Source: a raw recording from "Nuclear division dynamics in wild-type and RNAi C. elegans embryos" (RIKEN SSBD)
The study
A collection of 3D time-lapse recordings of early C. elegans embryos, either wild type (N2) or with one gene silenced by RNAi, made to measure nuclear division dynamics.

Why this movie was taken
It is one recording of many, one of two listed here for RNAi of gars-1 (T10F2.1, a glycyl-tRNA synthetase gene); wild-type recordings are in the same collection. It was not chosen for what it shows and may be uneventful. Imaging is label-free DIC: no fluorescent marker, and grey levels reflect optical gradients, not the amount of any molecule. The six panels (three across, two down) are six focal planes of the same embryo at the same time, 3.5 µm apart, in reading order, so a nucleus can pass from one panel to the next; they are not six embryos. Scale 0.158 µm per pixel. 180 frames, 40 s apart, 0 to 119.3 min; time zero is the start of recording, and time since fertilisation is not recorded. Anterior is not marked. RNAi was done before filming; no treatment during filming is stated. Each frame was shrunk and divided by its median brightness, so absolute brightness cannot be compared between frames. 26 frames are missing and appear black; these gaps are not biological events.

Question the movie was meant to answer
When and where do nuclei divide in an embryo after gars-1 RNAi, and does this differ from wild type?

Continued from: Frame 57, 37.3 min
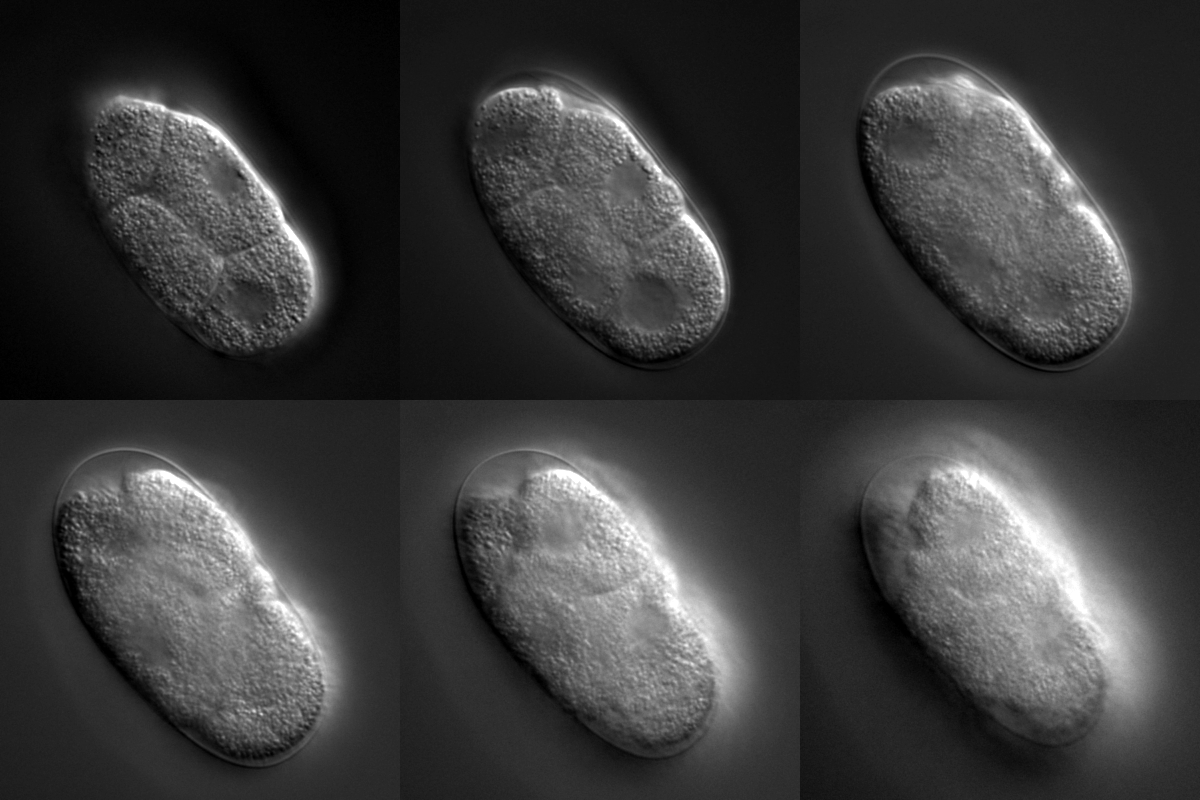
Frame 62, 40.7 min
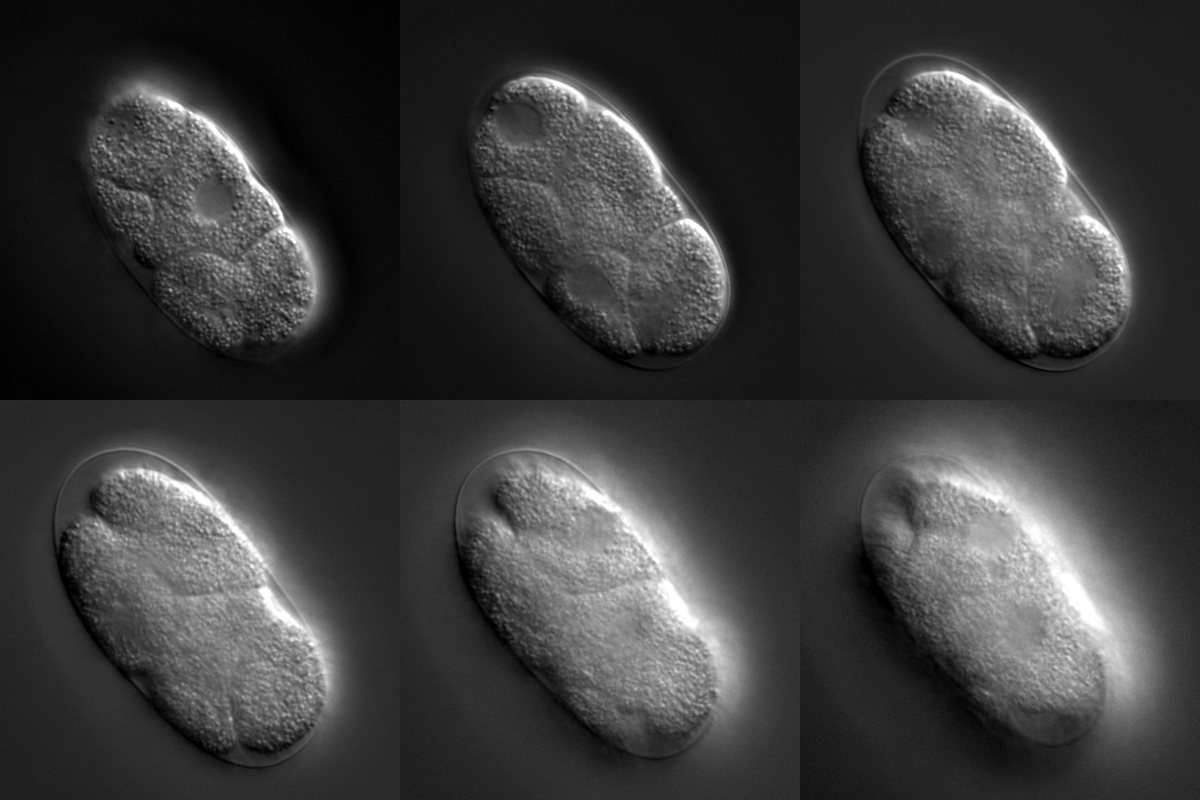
EMS has divided into an anterior MS and a posterior E, bringing the embryo to about seven cells. EMS stretched posteriorly along P2 at 38.0 min, consistent with anaphase. By 38.7 min its ends were separate in the upper plane, with an ABp daughter filling the gap between them. Whether the furrow has closed at every depth is unclear, but E holds a clear rounded nuclear area by 40.7 min. In wild type, Wnt and Src signals from P2 orient this spindle lengthwise, so the anterior–posterior split is consistent with working signalling, though it is not direct proof.

The AB daughters have returned to interphase: sharp round nuclei fill out in the upper planes, with paired clear areas in the deepest, supporting two roughly left–right divisions.

P2 kept a rimmed nucleus until about 39.3 min. Its clear area is now diffuse while the cell rounds up and its dorsal cleft deepens, so it is probably entering mitosis, roughly four minutes after EMS. The lineage order still looks normal after gars-1 RNAi.

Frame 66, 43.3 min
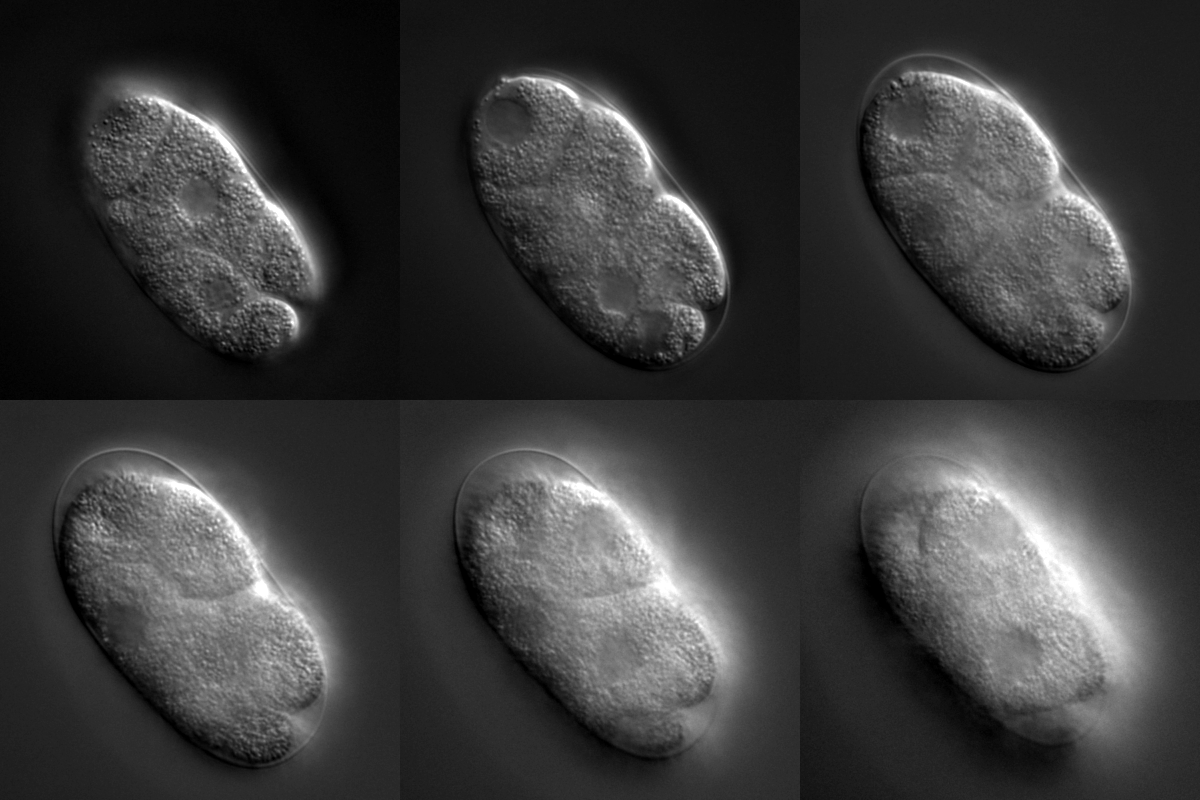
P2 has entered cytokinesis, separating a larger dorsal C from a smaller P3 beside E and bringing the embryo to about eight cells. A cleft opens at P2's posterior surface by 42.0 min and deepens through 43.3 min, especially in the upper planes, though closure at every depth is unclear. P3's rounded end now holds a yolk-poor area next to E's nucleus, probably its re-forming nucleus. In wild type, P2 reverses its polarity so that the germline daughter stays beside E; this size difference and placement fit that behaviour.

P2 lost its nuclear rim after about 39.3 min, so it took under three minutes to furrow, similar to P1. Mitosis itself therefore shows no obvious slowing after gars-1 RNAi.

E's nucleus becomes rounder and sharper, consistent with interphase import. The deep anterior cleft between ABa's daughters flattens by 42.0 min as mitotic rounding relaxes and the cells spread against one another; their nuclei remain intact.

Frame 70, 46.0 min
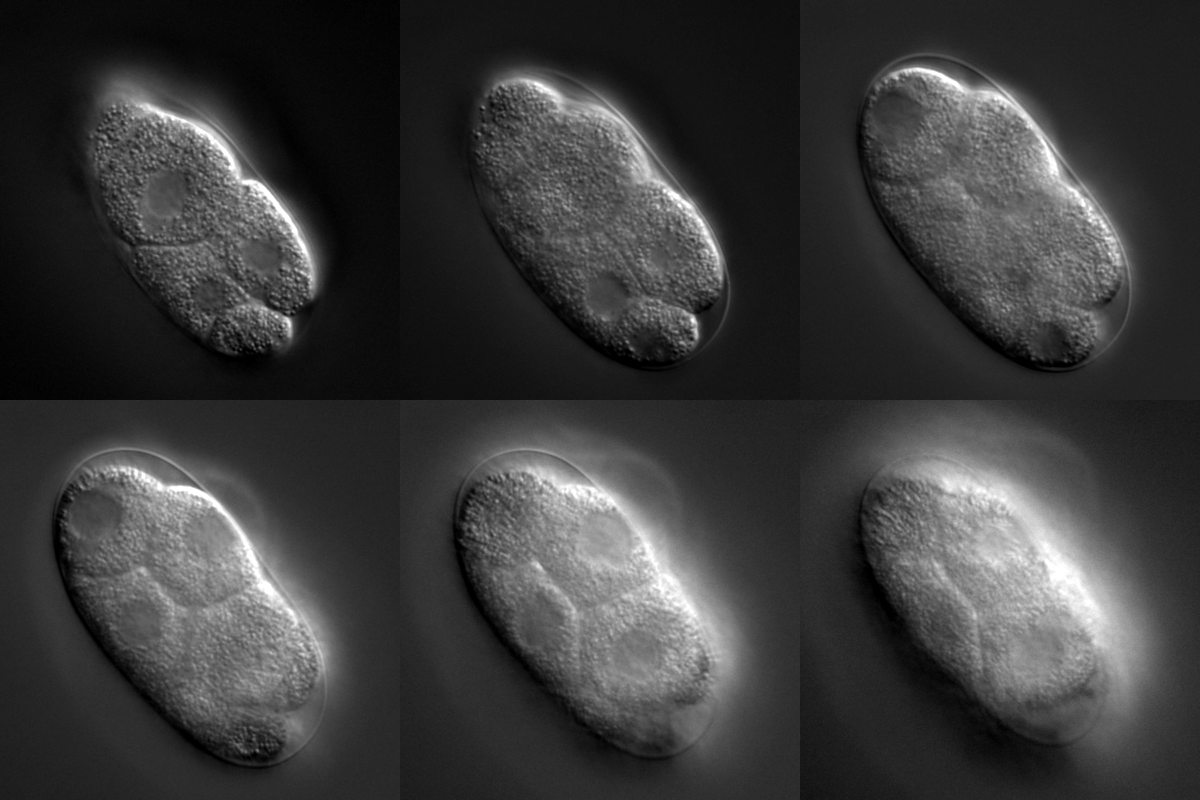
The embryo has settled at eight cells and is repacking, while P2's daughters return to interphase. C's nuclear area is clear in the second plane by 45.3 min and round in both upper planes by 46.0 min. P3 flattens against C and E as their posterior cleft narrows, consistent with relaxed mitotic rounding and nearly finished cytokinesis.

The upper ABa daughter withdraws from the top plane and its nucleus moves several microns deeper, while the upper ABp daughter spreads forward above it. MS and the deeper AB cells also gain crisp boundaries. Contact-driven movements, perhaps the chiral rearrangements known in wild type, could produce this, but some rolling of the embryo is also possible because several cells shift together.

The upper ABp daughter's nucleus is larger and more irregular at 46.0 min, so it may be nearing envelope breakdown, about 13 minutes after its parent's. No spindle or new furrow is clear. Timing thus still shows no gross slowing after gars-1 RNAi.

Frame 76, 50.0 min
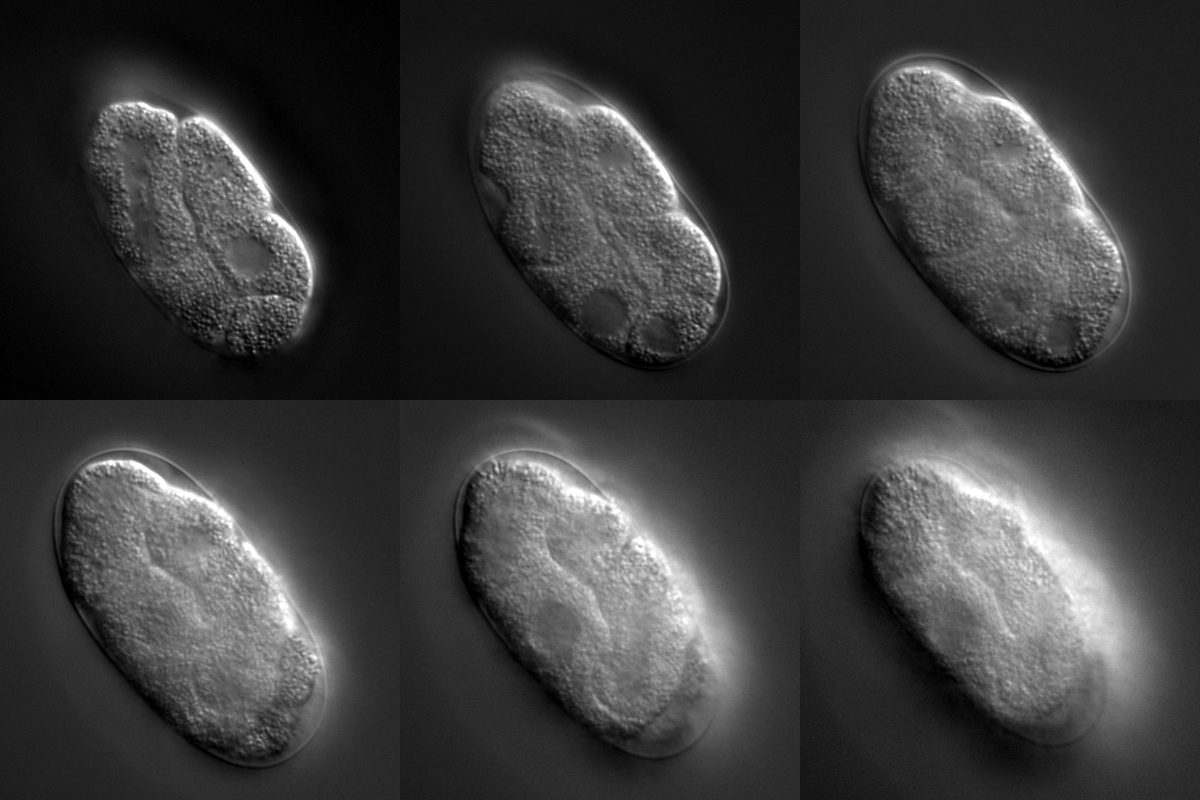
The four AB granddaughters have entered their next mitosis, and the AB lineage again leads the other cells. The upper AB cell's nucleus was still large at 46.7 min, then became an irregular, oblique clear area by 48.0 min, supporting imminent envelope breakdown. By 50.0 min an upper AB cell holds a long, yolk-poor streak parallel to the embryo's axis, consistent with anaphase. The other AB nuclei have also lost their distinct outlines, although their spindles are not clear.

The lengthwise membrane beside the streak runs parallel to it, so it is probably a contact with another AB cell rather than that cell's furrow. A ventral indentation level with mid-spindle, one plane deeper, may be the furrow starting. The missing images leave two minutes unobserved, so this extensive repacking cannot be traced cell by cell.

MS, E, C and P3 retain nuclei. AB breakdown comes roughly 15–17 minutes after the previous round, so any slowing after gars-1 RNAi would be modest.

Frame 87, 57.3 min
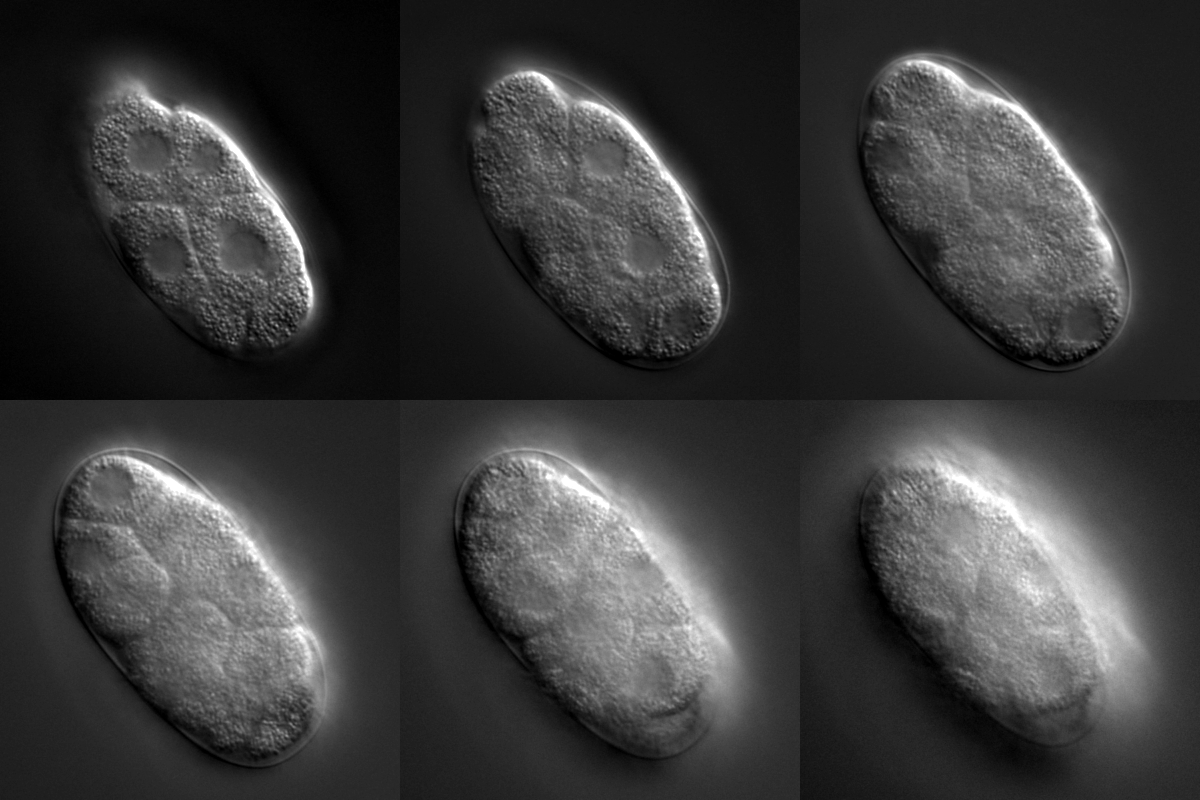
The AB lineage has finished another round of division and its daughters are back in interphase, while MS has gone through mitosis and E is now entering it. By 51.3 min a membrane crosses the cell that held the lengthwise streak, so that streak was an anaphase spindle and the ventral indentation its furrow. Small nuclei re-form in its daughters by 52.7 min, then grow and sharpen; three AB nuclei now lie in the uppermost plane. Not every AB division is resolved.

MS leads E. Its large deep nucleus lengthens by 54.7 min and becomes a yolk-poor streak along the embryo's axis at 55.3, consistent with a spindle. A ventral furrow opens from 56.0 min, and by 57.3 a rounded anterior daughter stands out, so the embryo has about 13 cells if that furrow has closed. E keeps a nuclear area to about 56.0 min and then loses its outline. Breakdown therefore comes roughly 18 minutes after EMS's in MS and 20 in E. C retains a large, crisp nucleus and P3's is still rimmed, now one plane deeper. This AB, MS, E, then C and P3 order matches the longer cycles of the wild-type posterior lineages, so gars-1 RNAi has not visibly disrupted lineage timing.

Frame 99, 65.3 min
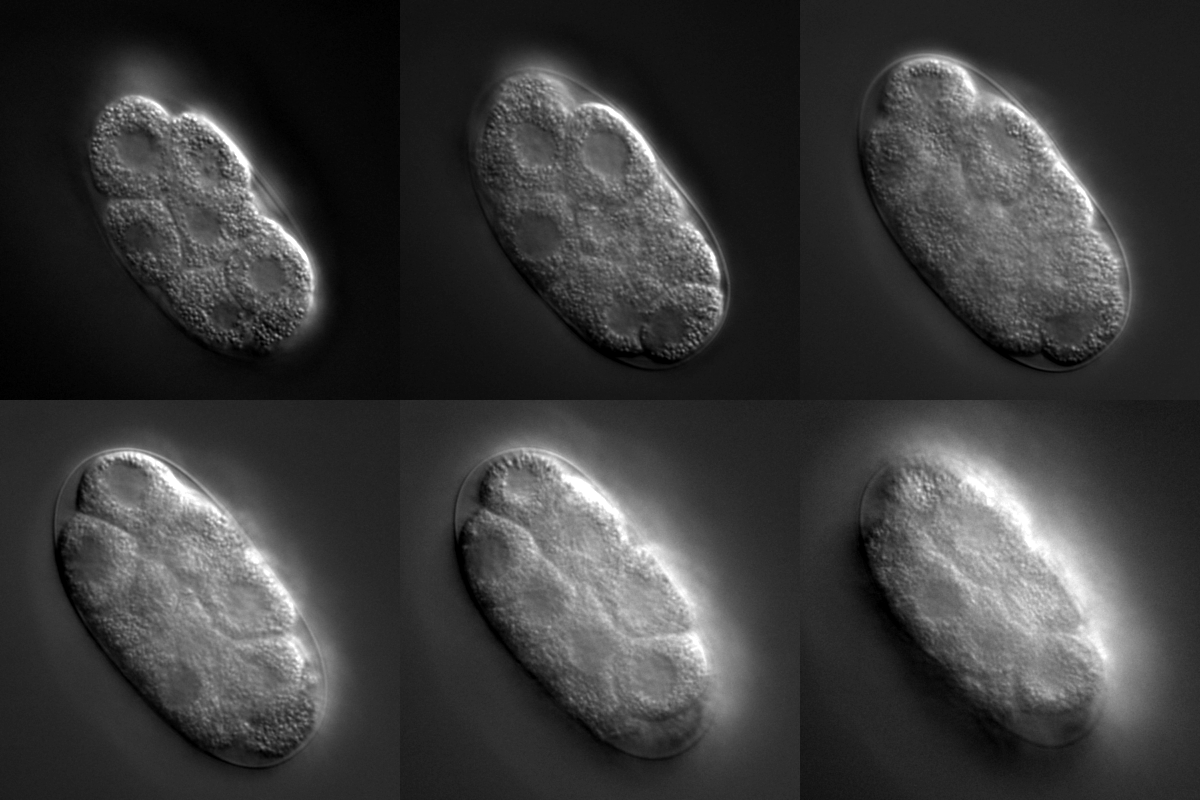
C has now divided lengthwise into Ca and Cp, while the AB cells remain in interphase. C's large dorsal nucleus is clear at 58.7 min, fades by 60.0 and has given way to a yolk-poor streak by 61.3, consistent with anaphase. By 62.6 min a deep dorsal notch marks its furrow, and by 65.3 min nuclei have re-formed in both daughters, larger and crisper in Cp than in the more central Ca. Breakdown comes about 21 minutes after P2's, longer than the AB interval, as wild-type C normally shows.

Ventrally, E has divided too: a rounded cell stands out beside P3 from 58.0 min, and by 60.0–60.7 two small round nuclei have re-formed, one in that cell and one deeper and further forward. The two MS daughters also rebuild round nuclei in the deep ventral planes, confirming that the earlier ventral furrow completed a division. P3 still holds a nucleus, making it the last of its generation to divide. The sequence thus remains wild-type-like after gars-1 RNAi, with no arrest.

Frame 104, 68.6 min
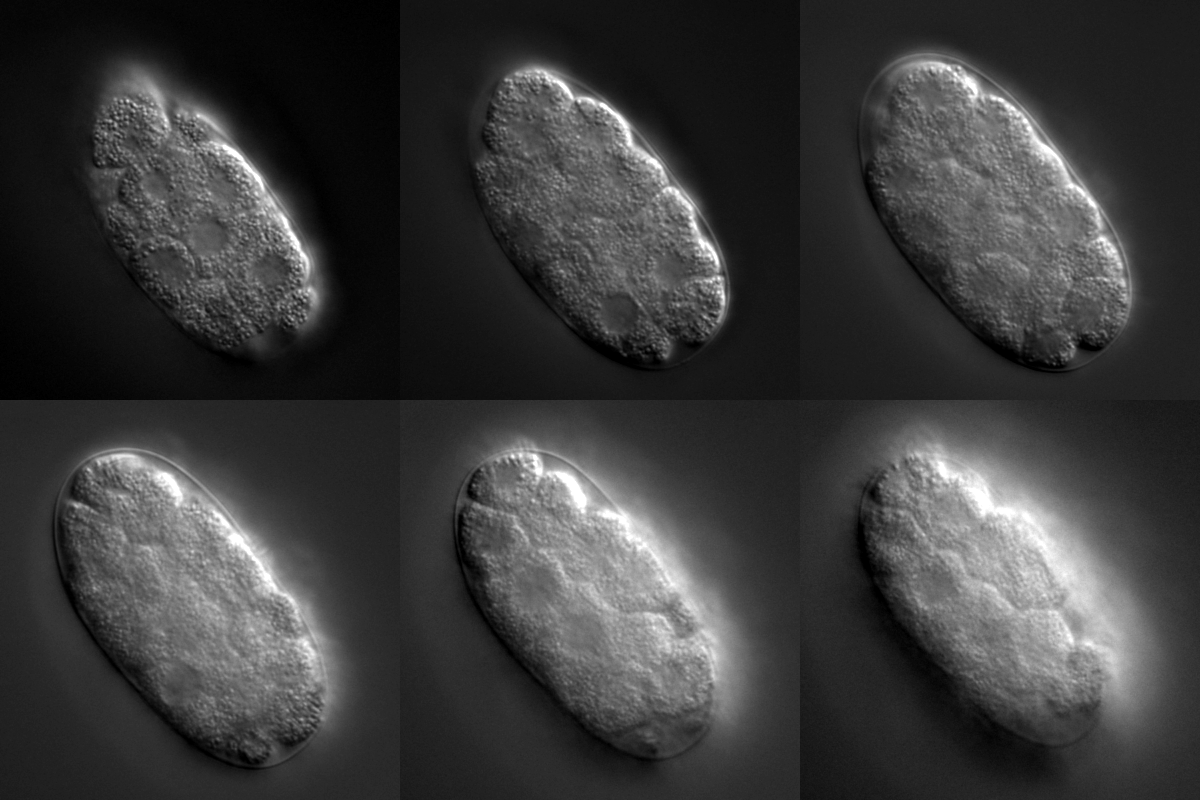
The AB lineage is going through another nearly synchronous division, which should roughly double its eight cells. Anterior nuclei in both upper and deep planes are distinct at 65.3–66.0 min, then mostly lose their outlines by 67.3, consistent with envelope breakdown. New anterior notches at 68.0–68.6 min, including one splitting a deep cell, are probably furrows, though not every pair is resolved. Breakdown comes about 18–19 minutes after the last AB round. This modest lengthening also occurs in wild type, so it is not by itself evidence of a gars-1 effect.

At the posterior tip, the cell that is probably P3 loses its nucleus between 66.0 and 68.0 min. By 68.6 clefts outline small rounded cells there, so it is probably dividing into D and P4, though P4 cannot be told apart.

Round nuclei persist in ventral cells, probably E and MS daughters. A deep posterior cell also loses its nucleus; that is too soon after C's division for a C daughter, so it is more likely AB-derived.

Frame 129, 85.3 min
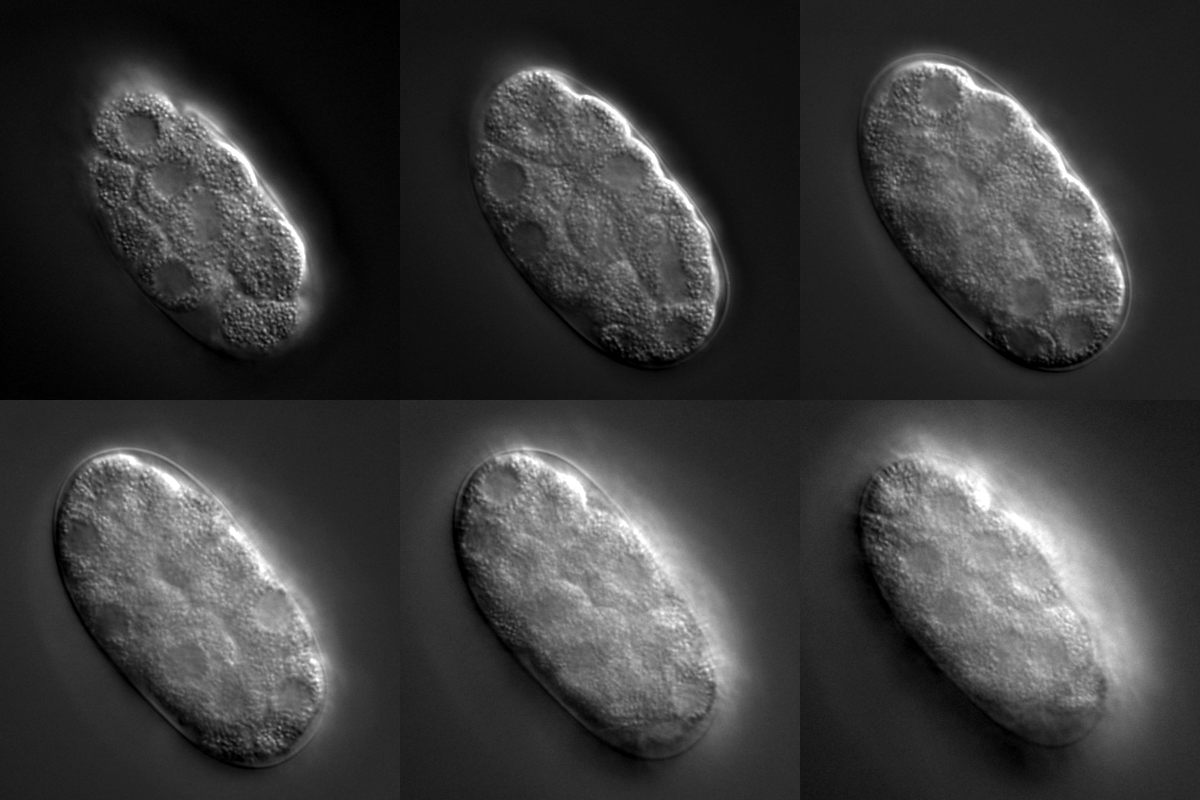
Through another interphase the MS daughters have probably divided, and the two C daughters are now in mitosis together. By 71.3 min the anterior cells have flattened together as their clefts shallow, and by 77.3 min crisp nuclei occupy many upper cells, so the last AB round probably produced daughters that rebuilt nuclei normally. In the deep ventral planes both MS daughters hold crisp nuclei to 74.6 min, lose their outlines near 76 as the cells round up, and are replaced by smaller clear areas by 78.6–80, roughly 21 minutes after MS broke down.

Between 83.3 and 85.3 min, a central upper cell and a large posterior-dorsal cell exchange round nuclei for long, yolk-poor zones roughly along the embryo's axis, consistent with spindles near metaphase or anaphase; neither has a clear furrow. Both nuclei can be followed back to C's division and stayed intact through the AB round at 67 min, so these cells are Ca and Cp, breaking down about 24 minutes after C. The anterior AB cells keep round nuclei, so each lineage is running its own cycle.

Two nucleated cells at the posterior tip, a small ventral one beside the posterior E daughter and a more dorsal neighbour, fit P4 and D. The E daughters' nuclei shift inward from the ventral side by about 2–3 µm between 73 and 83 min, as expected early in gastrulation, though rolling could contribute.

